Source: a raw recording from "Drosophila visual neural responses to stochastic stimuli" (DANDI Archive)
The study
The authors alter ion channel expression in single cell types of the fruit fly motion-detection circuit and ask how the timing of excitatory and inhibitory inputs sets speed tuning. T4 (light edges) and T5 (dark edges) are direction-selective; T4 receives excitation from Mi1 and Tm3 and inhibition from Mi4 and CT1.

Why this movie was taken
It is one of many recordings comparing T4 and T5 activity across manipulated and control flies, not chosen for what it shows, and may be uneventful. A living female overexpresses the potassium channel slowpoke in Tm3; GCaMP6f in T4 and T5 brightens as calcium rises. Two-photon imaging, optic lobe. Left: fluorescence, fixed contrast. Right: dF/F against each pixel's 25th percentile in this clip, from -35.4% (black) to +574.5% (white), dim pixels damped. The clip covers 0 to 59.69 s in 195 frames, each averaging 4 raw frames (about 0.31 s), so faster changes are blurred; it is the first 780 of 12762 raw frames. Times assume 13 Hz (a series header says 3 Hz, taken as an error). Stored frames appear already motion-corrected, so jumps or black margins may occur; bleaching is uncorrected. Stimuli and their times are not stored; horizontal stripes or uniform flicker are probably stray stimulus light. Scale and orientation are unknown; no structures are labelled.

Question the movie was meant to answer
When, where and how strongly does calcium in T4 and T5 neurons change during a visual-stimulus session in a fly with slowpoke overexpressed in Tm3?

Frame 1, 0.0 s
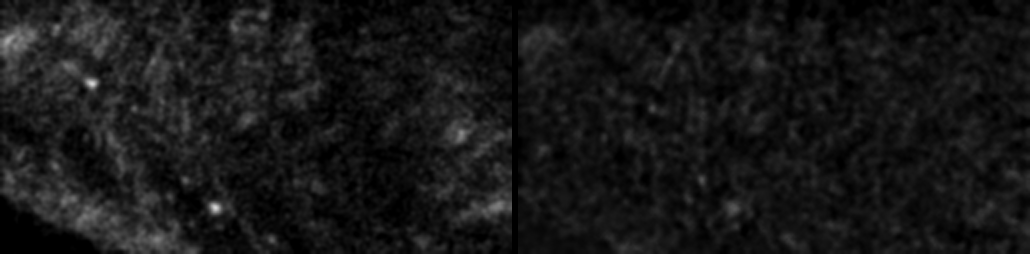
T4 and T5 neurons are the first strongly direction-selective cells on the fly's two motion pathways. T4 dendrites in the medulla compare inputs from neighbouring points in space: Mi1 and Tm3 excite them, while Mi4 and CT1 inhibit them. T5 does the equivalent for dark edges in the lobula, and both send axons to the lobula plate. When excitation outweighs inhibition, the neurons depolarise, calcium enters through voltage-gated channels, and GCaMP6f brightens, with a lag of some tenths of a second. Slowpoke is a calcium- and voltage-activated potassium channel, so extra copies in Tm3 probably shorten or weaken its depolarisation, altering one excitatory input to T4. T5 does not depend on Tm3 in the same way and offers a useful comparison.

At the start the T4/T5 population is near its resting calcium level: dF/F is low and patchy across the field, including the close-up, with no coordinated group of active terminals. Resting GCaMP6f is strongest in neuropil along one edge and in patches toward the opposite side, with faint thin processes between them. Two compact bright spots could be swellings or neurites rich in sensor; only the lower one also shows slightly raised dF/F. Without labels, I cannot assign these regions to T4 or T5 layers.

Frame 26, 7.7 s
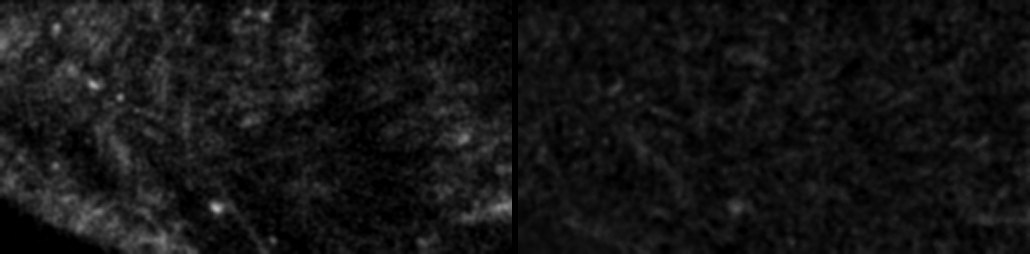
The T4/T5 population stays near resting calcium for almost all of these 7.7 s, and the central field stays silent throughout. In other studies, T4 and T5 calcium rises strongly for preferred motion but little for static scenes, so quiet is expected if no effective motion reached this region. The stimulus is unknown, however, so this silence cannot be credited to slowpoke in Tm3, especially as T5 should not depend on that input.

One local event breaks the quiet at the start. A patch of neuropil beyond the upper bright spot rises by roughly 30% dF/F at 0.3 s and is back near rest by 1.2 s, and neuropil at the opposite border rises modestly at 0.6 s. A rise and decay this ordered looks more like a small calcium response than like residual calcium alone, but what drove it is not recorded. The upper spot itself changes brightness while a smaller neighbour comes and goes, which fits thin neurites drifting slightly through the focal plane. The lower spot keeps its weak dF/F elevation throughout, without a sharp rise and decay, so it is probably not responding to a discrete stimulus.

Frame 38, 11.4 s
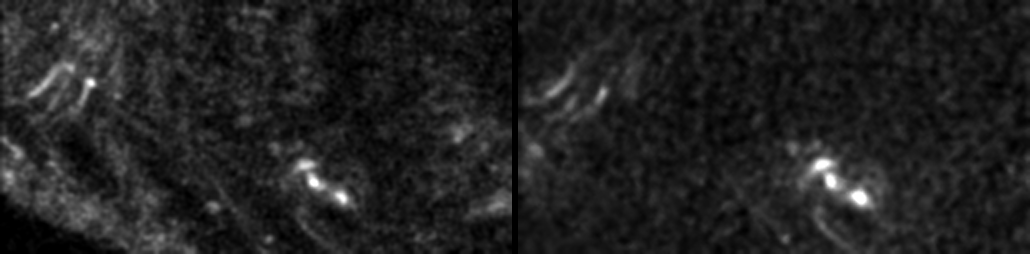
Separate groups of T4/T5 processes now become active in turn, ending the quiet period, probably because a light edge is crossing the view. From about 8.6 s the background rises by nearly the same amount in dim and bright tissue, as stray light from a brightening screen would, whereas calcium would lift the labelled processes most. Rising light should drive T4 rather than T5, so much of this activity is probably Tm3-fed.

Thin parallel neurites near the upper bright spot brighten first, by 9.5 s, and the active set there then shifts to neighbours farther from the centre. In the central field, activity marches inward along a chain: swellings at the field's border brighten by 10.2 s, their neighbours follow, and at 11.4 s, when the first are dark, three swellings farther along flare from baseline to near the top of the dF/F scale within about 0.6 s. The upper spot holds its place, so these are probably calcium transients. Such orderly recruitment fits an edge crossing neighbouring points of a retinotopic map. The swellings could be axon terminals in one lobula plate layer, although nothing labels them.

The lower spot also loses its raised dF/F at 11.4 s, perhaps through a slight focus change.

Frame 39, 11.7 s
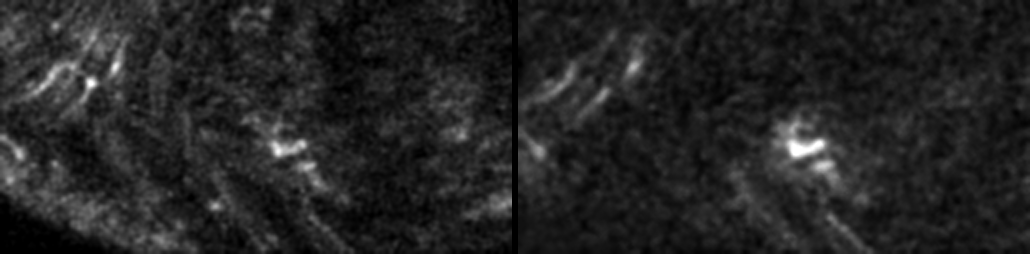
Activity in the central cluster passes to the next set of T4/T5 processes within one frame, about 0.3 s, continuing the march away from the field's border. Of the three flared swellings, the one farthest from the upper neurites loses about four-fifths of its signal, the middle one more than half and the nearest about a third. Just beyond it, toward the upper neurites, a bent, branch-like process now saturates the dF/F scale. Long thin neurites running away from the cluster also show modestly raised dF/F, possibly axons of the same cells.

The swellings lit first have faded furthest, as expected when an edge has already passed them. GCaMP sensors of this kind lose signal at about 1-5 per second at 20 °C (PMC5138832), which allows up to roughly four-fifths in one frame. Calcium clearance can therefore explain the fall without a focus shift, and both original spots keep their positions.

Near the upper spot, a neurite on its central side brightens while its neighbours stay lit. These thin processes lie outside the chain of swellings and may be axons of cells serving other points in space, so they need not follow the same order.

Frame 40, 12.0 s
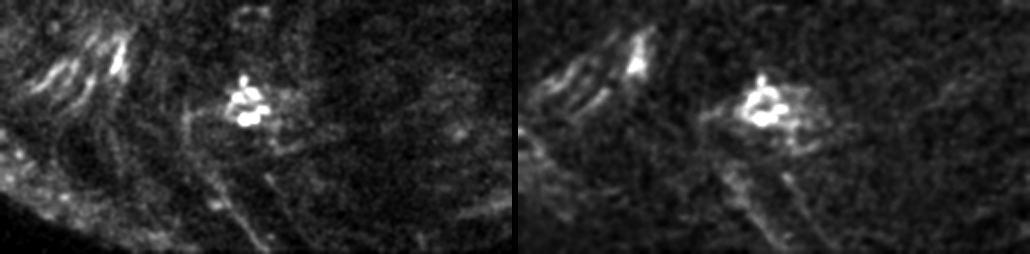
Strong calcium activity continues in the central T4/T5 processes and advances another step in the same direction, closer to the upper neurites. The bent process seen at 11.7 s loses about two-thirds of its signal, and a beaded ring of swellings beyond it saturates the dF/F scale. Such beads could be boutons or dendritic varicosities, and faint neurites extend from the ring.

Successive steps along one path, each with the older site fading behind the new one, fit an edge recruiting retinotopic neighbours, and the fading is within GCaMP6f's range. The upper spot is no longer distinct beside its brightened neurites, so a small focus change is possible. However, the lower spot and a fainter spot beyond the upper one keep their places, so a shift in depth is unlikely to have produced the ordered sequence.

On the central side of the upper spot's position, the neurite brightens sharply, nearing the top of the scale, while others stay modestly raised. Background light is still climbing, so these are probably T4 processes responding to brightening.

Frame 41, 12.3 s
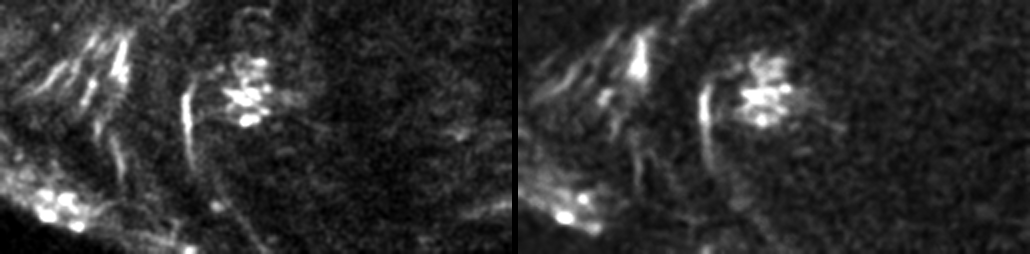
The active T4/T5 arbor in the centre stays at high calcium, and its activity edges forward along the same path. The beaded ring gives way to a branched, still saturated core, with a dimmer lobed tuft now lit on its leading side. The advance is slower in this frame but has not stopped, which still fits a moving edge.

A long neurite beside the arbor brightens strongly, and a faint arc from its bent tip reaches toward the tuft. It is probably the stalk of an active cell, carrying calcium along an axon or connecting neurite. The far stretch of this path was raised at 12.0 s and is now dimmer, either because different axons follow one another or because one slanted process shifts slightly in focus.

Several round swellings in the edge neuropil also flare from low dF/F, roughly doubling the fluorescence of that region in one frame. Nearby compact spots stay in place, so real calcium entry in other cells is more likely than a shared focus shift. With the background light still rising, these are probably T4 processes, although the swellings could be dendrites, terminals or cell bodies. The upper parallel neurites remain active, so three separate regions now show raised signal.

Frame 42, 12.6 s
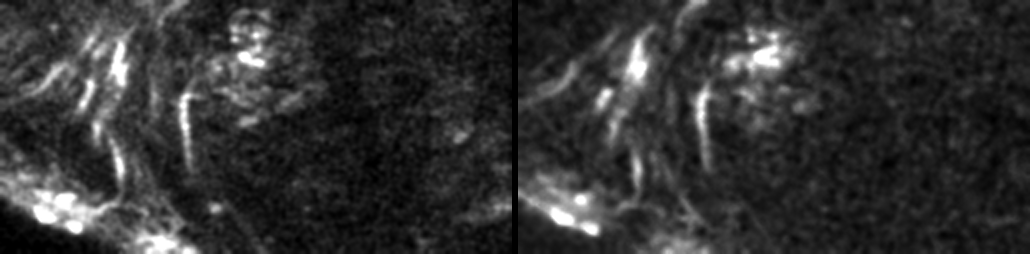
The central T4/T5 arbor keeps high calcium as its peak moves on to the next branches. The saturated core fades to dim fragments, while the tuft on its leading side becomes a saturated forked process with a few bead-like swellings. The path bends here, running alongside the upper neurites rather than toward them, as a curved row of retinotopic terminals would, so the change of course does not argue against an edge.

The core's loss, about four-fifths in 0.3 s, is close to the fastest that GCaMP6f allows, so a slight focus change may add to it. The stalk-like neurite dims only slightly and holds its place, and the edge neuropil keeps its texture, so the plane is fairly steady. I cannot see a continuous link between stalk and fork.

The upper neurites and edge swellings stay elevated, which makes a one-frame flash of stimulus light unlikely there. More edge neuropil brightens nearby, with modest dF/F, and fine fibres now connect it visually toward the upper neurites. This spread, while background light is near its highest, suggests T4 cells in several parts of the map being excited as the screen fills with light.

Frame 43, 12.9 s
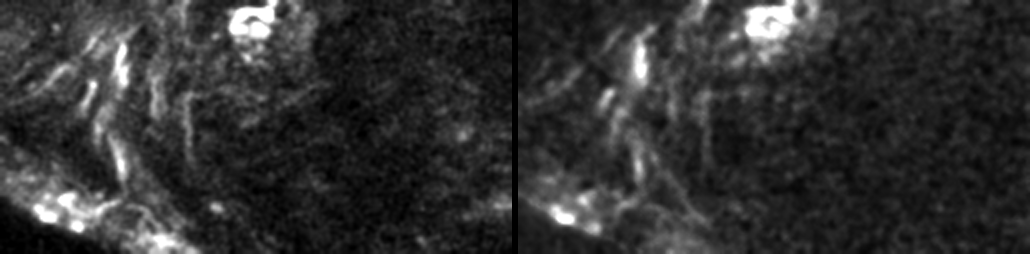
The central T4/T5 cluster stays at high calcium as its peak advances once more, onto a ring of swellings just beyond the fork. This ring has been visible as a dim outline since the start of the movie, so it lights up in place and was not brought in by a change of plane. It now saturates dF/F and runs up to the edge of the field, so part of the arbor may lie outside it. The fork has faded to a few modestly raised patches.

Since 10.2 s activity has therefore crossed the field along one curved row of swellings, each lit for about 0.3-0.6 s. That is how terminals of neighbouring T4 cells would respond to a light edge.

The stalk-like neurite dims sharply in the same interval without moving sideways. It fades along with the fork, which fits both belonging to one cell whose excitation has ended.

The brightest upper neurite stays active in place, while its outer neighbours and most edge swellings weaken modestly. That milder decline could be calcium being cleared. A thin fibre between these two regions stays visible, so activity there has not ended.

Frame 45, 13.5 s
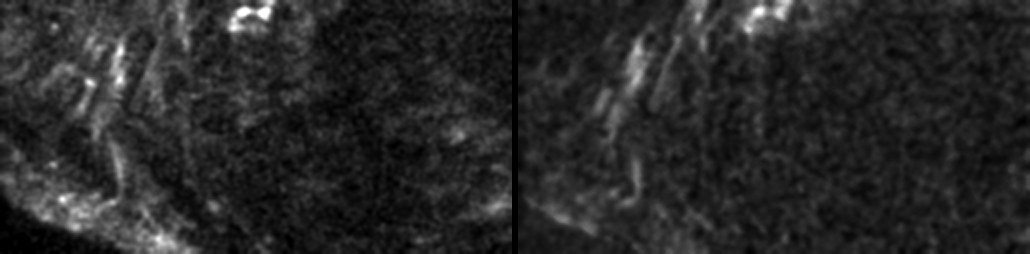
Calcium signal is now falling across all three active T4/T5 regions, the first shared decline since activity began at 9.5 s. The edge swellings fade stepwise, dimming by 13.2 s and returning nearly to baseline by 13.5 s. The brightest upper neurite stays in place but also weakens. This graded loss over about 0.6 s fits falling excitatory drive, with calcium being pumped out and GCaMP6f releasing it.

In the centre the march has reached the field's border. The ring holds near saturation until 13.2 s, then shrinks to a lobed remnant there, while its lower patches and the stalk-like neurite have largely vanished. Activity may be continuing outside the imaged field.

A small swelling flares briefly between the ring and the upper neurites at 13.2 s, and a thin straight neurite emerges beside the brightest one by 13.5 s. These are probably late local responses, though a small focus change could reveal them too. The background light has stopped rising, so the decline fits a light edge that has finished crossing this part of the view and left nothing moving behind it.

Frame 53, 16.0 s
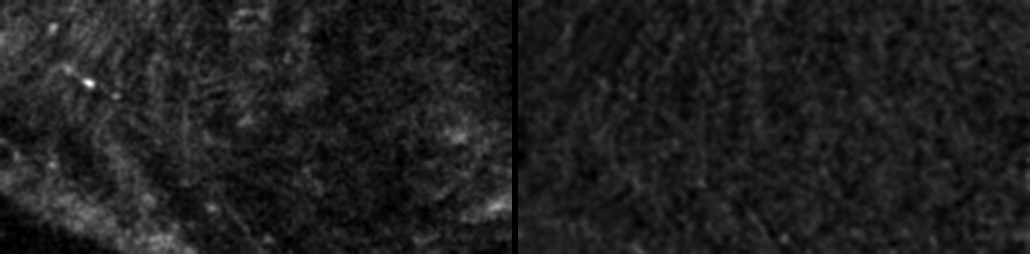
The T4/T5 population returns to resting calcium, ending the active episode that began at 9.5 s. The central arbor loses most of its signal within 0.3 s, and the edge neuropil and the fibre leading to it fade by about 14.5 s. The brightest upper neurite declines last and more gradually, is weak at 14.8 s and is near baseline by 15.1 s.

This slow tail looks like real calcium clearance, as pumps remove calcium and GCaMP6f releases it. The compact upper and lower spots are distinct again by 13.8 s and 14.5 s and hold their places while the neurite fades, so the plane is fairly steady. The central ring also stays visible as a dim outline with little dF/F, as resting sensor.

The background does not return to its starting level. It stays raised by nearly the same amount in dim and bright tissue, and even in the empty corner beyond it, so it is stray light and not calcium. The screen has probably stayed bright, and T4 and T5 fall silent because steady light carries no motion. At 16.0 s the lower spot dims while a thin neurite appears nearby, probably a small focus change.

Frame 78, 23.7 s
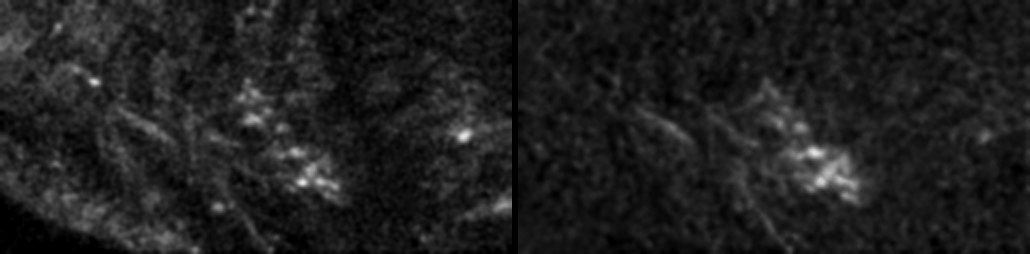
The T4/T5 population rests for more than six seconds, then responds again as the background light falls, so T5, the dark-edge cell, is the likelier source. Stray light begins to drop at about 20 s. A long neurite at the field's border and a patch in the opposite neuropil brighten first, at 22.8 s. By 23.4-23.7 s the central swellings form a chain, weaker toward the upper spot and brightest at its far end, where lobed, branch-like processes approach the top of the scale.

The chain occupies much the same curved row that lit up from 11.1 to 12.0 s. T4 and T5 cells with the same preferred direction are known to send axons to the same lobula plate layer (PMC6361130), so these swellings could be neighbouring T4 and T5 terminals.

Both compact spots and the edge neuropil stay almost in place, so this is probably real calcium entry after depolarisation. Neurites near the upper spot and past the lower spot brighten more modestly, perhaps as axons of the same cells. The edge neuropil, strongly active while light was rising, stays quiet, which would fit it belonging mainly to T4.

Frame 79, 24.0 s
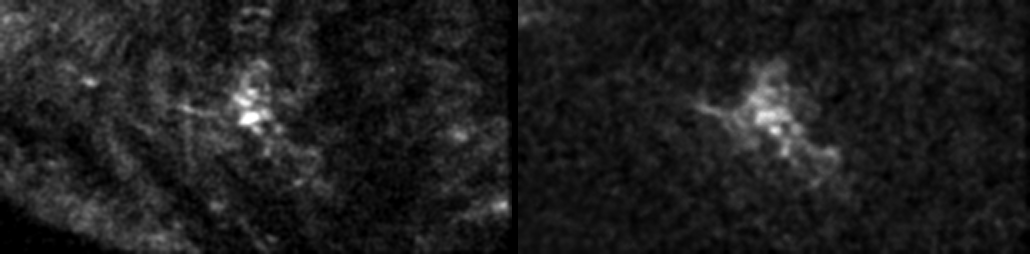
The central T4/T5 arbor stays at high calcium as its peak moves from the far end of the chain to the end nearer the upper spot. Swellings there, only weakly raised at 23.7 s, now fuse into a lobed cluster near the top of the dF/F scale, while the brightest far branches fade to a dim, looped outline within 0.3 s. A short thin neurite now runs into the cluster from the upper-spot side, perhaps its connecting stalk.

The step follows the same route, in the same direction, as the march at 11.7-12.0 s. A repeat of the order favours an edge recruiting successive retinotopic inputs over a change of focal plane, which would have to retrace its path. The far-end loss is largely within what GCaMP6f decay permits in one frame, so calcium clearance can account for most of it.

The longer neurites near the upper spot and past the lower spot fade at the same time, and a patch of neuropil beyond the upper spot begins to brighten. Background light is still falling, so T5 cells with the same preferred direction as the earlier T4 cells are probably responding.

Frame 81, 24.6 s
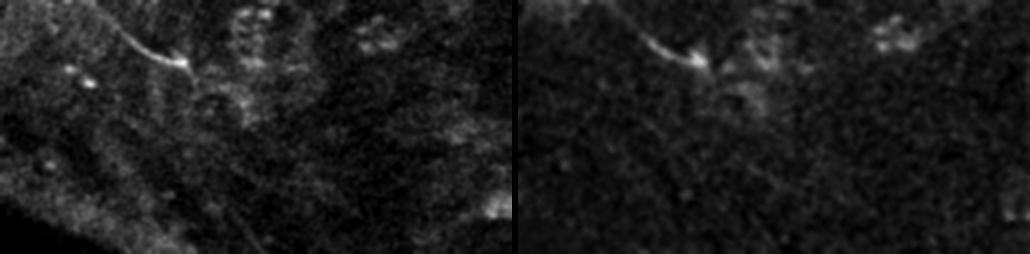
Calcium activity advances beyond the central T4/T5 core to neighbouring groups farther from the chain's original far end. By 24.3 s the arbor shrinks to a compact core with a beaded process, while separate swellings brighten just beyond it. By 24.6 s the core is nearly dark, and a long, curved neurite with a swollen tip is strongly active, probably an axon or connecting process. A separate cluster of bouton-like swellings, only faintly raised at 24.3 s, also brightens.

Since 23.4 s the active set has moved steadily in one direction, retracing the route of the first episode almost exactly 12 s later. That is strong evidence for a repeated moving edge crossing successive retinotopic columns. The upper spot holds its place, although its neighbouring spot is brighter, so small focus changes may still alter single branches.

Neuropil beyond the upper spot also flares at 24.3 s and fades by 24.9 s. It rose briefly at 0.3 s but stayed quiet while light was rising, whereas the edge neuropil did the opposite. The two regions may hold T5 and T4 processes respectively, perhaps their dendrites or axon tracts.

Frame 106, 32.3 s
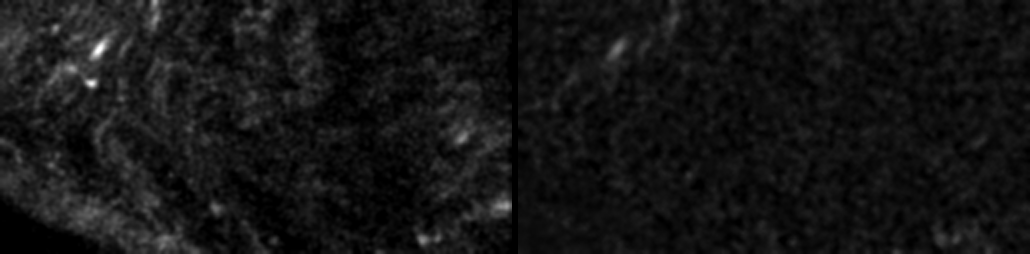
The T4/T5 population returns to resting calcium by 25.8 s, ending the second active episode, and stays quiet for about six seconds. Before that, at 24.9-25.2 s, the sweep finishes on the ring of swellings at the field's border, the same place where the first one ended. The curved neurite and swellings lose nearly all their dF/F within about 1.2 s, slow enough for calcium to be pumped out and GCaMP6f to release it. The ring's resting outline stays visible and the upper spot holds its place, so these swellings have gone silent rather than left the plane.

Background light falls back to about its starting level by 26.5 s, as if a dark edge had covered the screen. T4 and T5 then rest in steady darkness, as they did in steady light.

At 32.3 s, as the background begins to rise again, thin neurites near the upper spot brighten with modest dF/F, and two small swellings in the neuropil on the opposite side rise slightly, while the central arbor stays quiet. Neurites near the upper spot also led the first episode, so a new bout of light-driven T4 activity may be starting. The lower spot is faint, so a small focus change could contribute.

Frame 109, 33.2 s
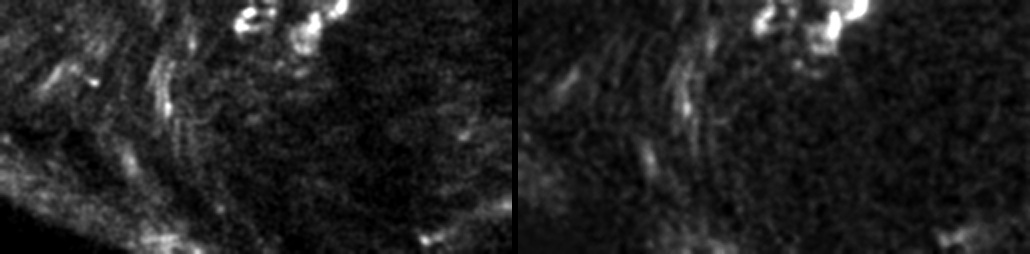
A third bout of calcium activity takes hold as the background light climbs again, so T4 is again the likelier source. Parallel neurites near the upper spot brighten by 32.6 s, while the central swellings are still silent. By 32.9 s a central cluster at the border of the field saturates dF/F, and a bundle of thin neurites between it and the upper spot switches on. By 33.2 s activity extends inward to smaller swellings, and a short neurite and patches of the edge neuropil rise modestly as the first neurites weaken.

This time activity starts at the border where the two earlier sweeps ended, and its swellings lie mostly beside the earlier row rather than on it. In the lobula plate, adjacent layers of T4/T5 terminals represent opposite directions of motion (PMC7069908), so an edge moving the other way could be exciting cells of the neighbouring layer. The early neurites and late swellings probably belong to different cells, since calcium would rise nearly together within one cell. The upper spot stays in place, arguing against sideways displacement. The neuropil on the opposite side brightens only modestly.

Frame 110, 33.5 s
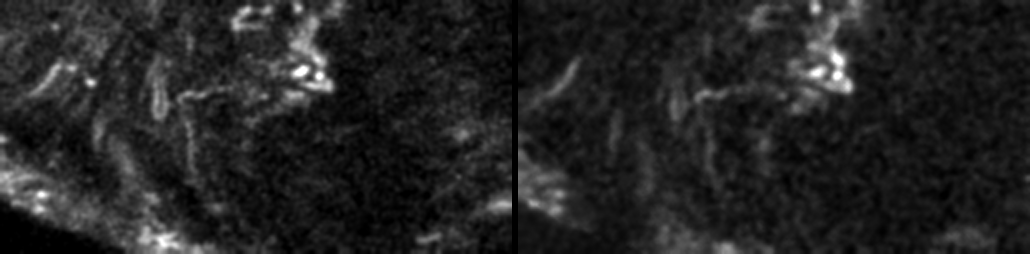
Calcium activity moves further inward from the field's border, continuing the third bout in the direction opposite to the first two. A central swelling that was modestly raised at 33.2 s now saturates dF/F beside two newly bright beads and a tapering lobe, while the border cluster fades to a dim outline. Recruitment of neighbouring T4 terminals by a light edge fits this well, since their signal began building a frame earlier and the sites lit first fade first. The border loss is fast but within what GCaMP6f decay permits, and the outline left behind shows that the cluster is still in the plane.

A thin neurite now runs from near the swellings toward the upper-spot side, where it turns sharply alongside the weakening bundle. It could be the stalk of an active cell, because T4 and T5 neurites are known to link dendrite, axon and cell body through branch points, but the final link is unclear.

The neurite beside the upper spot strengthens again and part of the edge neuropil brightens, as it did when light rose before, which supports the idea that this neuropil belongs mainly to T4. The opposite neuropil weakens. The upper spot barely moves, arguing against large sideways displacement.

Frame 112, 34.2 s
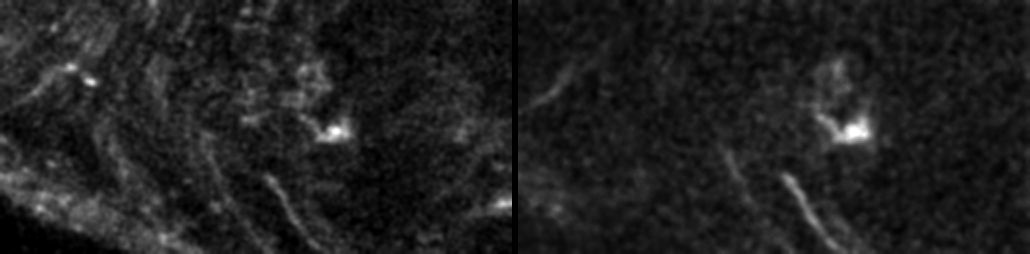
The third bout keeps advancing in the same direction, away from the field's border, as T4/T5 processes become active in turn. At 33.8 s the central swellings still saturate dF/F while a long neurite switches on beside them. By 34.2 s they have dimmed, and a swelling with a short branch flares further inward, together with a second, parallel neurite shifted the same way.

Each neurite may be the stalk of a neighbouring cell, though no link to the swellings is visible. The dimmed swellings and first neurite remain faintly visible in place beside their successors, and the upper spot barely moves. This fits retinotopic neighbours responding to a passing edge. The direction is opposite to that of the first two sweeps, so the edge has probably reversed and T4 cells with the opposite preference are answering it. The loss within 0.3 s is within GCaMP6f's range.

The edge neuropil returns nearly to baseline and the neurite by the upper spot weakens, so activity is now mostly central. T4 is favoured only by the rising background light; the cells themselves are unlabelled.

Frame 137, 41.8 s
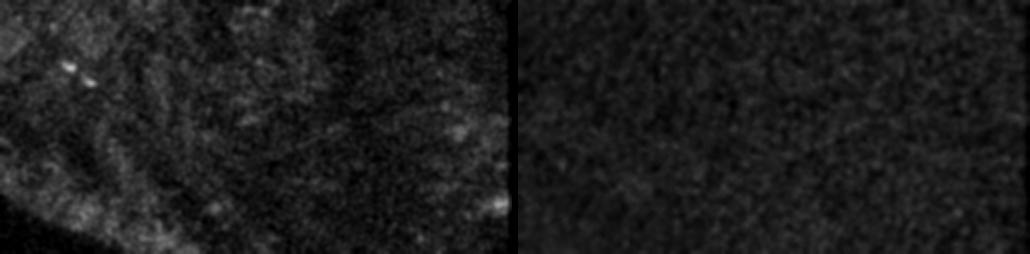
The third sweep runs to its end across the central T4/T5 terminals, and activity then passes briefly to a smaller set of processes before the population rests. At 34.5 s a hooked neurite deeper in the field is close to saturation beside faint swellings. By 35.1 s only two small swellings toward the opposite neuropil remain active, close to where the first sweep began. The third sweep thus crossed the field in reverse, in about 2 s.

Short neurite segments on the central side of the upper spot rise from 34.8 s, peak at 36.3-36.6 s, fade to a trace by 38.2 s and reach baseline by 39.4 s. The upper spot and its neighbour hold their places, so this slower rise and fall is probably real depolarisation followed by clearance. It accompanies a further rise in background light between about 36 and 38 s, so these neurites may be T4 axons whose cells view another part of the screen.

The background then stays high while the neurons are silent, as it did after the first bout. The first two sweeps passed the same swellings 12 s apart, and light has alternated with dark, so repeated stimulation is now much more likely than spontaneous activity.

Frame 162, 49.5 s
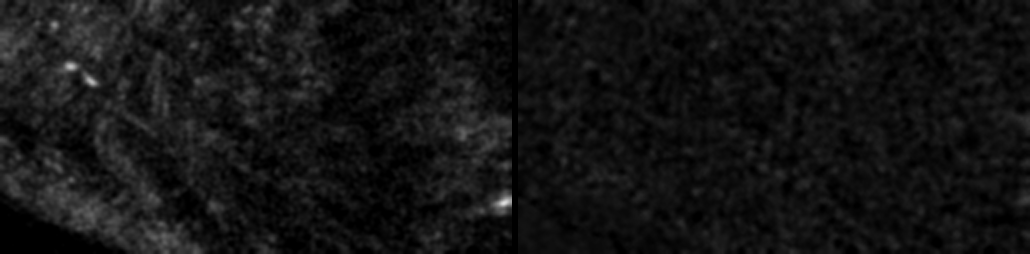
A fourth bout of calcium activity passes through the T4/T5 population between about 44.9 and 48.3 s while the background light declines, so T5 is probably the main source. By 45.5 s a central cluster near the field's border is strongly active, with one swelling saturating dF/F. Activity then marches inward, reaching smaller swellings by 46.5 s and a forked process by 46.8 s. This is the direction and the row of the third sweep, about 12 s later, so T5 cells of the same layer are probably answering a dark edge moving the same way.

Neuropil beyond the upper spot peaks at 46.2 s, as it did at 24.3 s when light was also falling, while the edge neuropil stays silent. Long diagonal neurites light up at 46.2-46.8 s, perhaps T5 axons. A swelling in the opposite neuropil flares last, reaching about 500% dF/F at 47.7 s.

The upper pair of spots holds its place, and most signals are near baseline by 48.3 s, slow enough for calcium clearance. The background reaches its low level by about 50 s. Light and dark bouts now alternate with matching order, which makes a repeated moving-edge stimulus very likely, though no record confirms it.

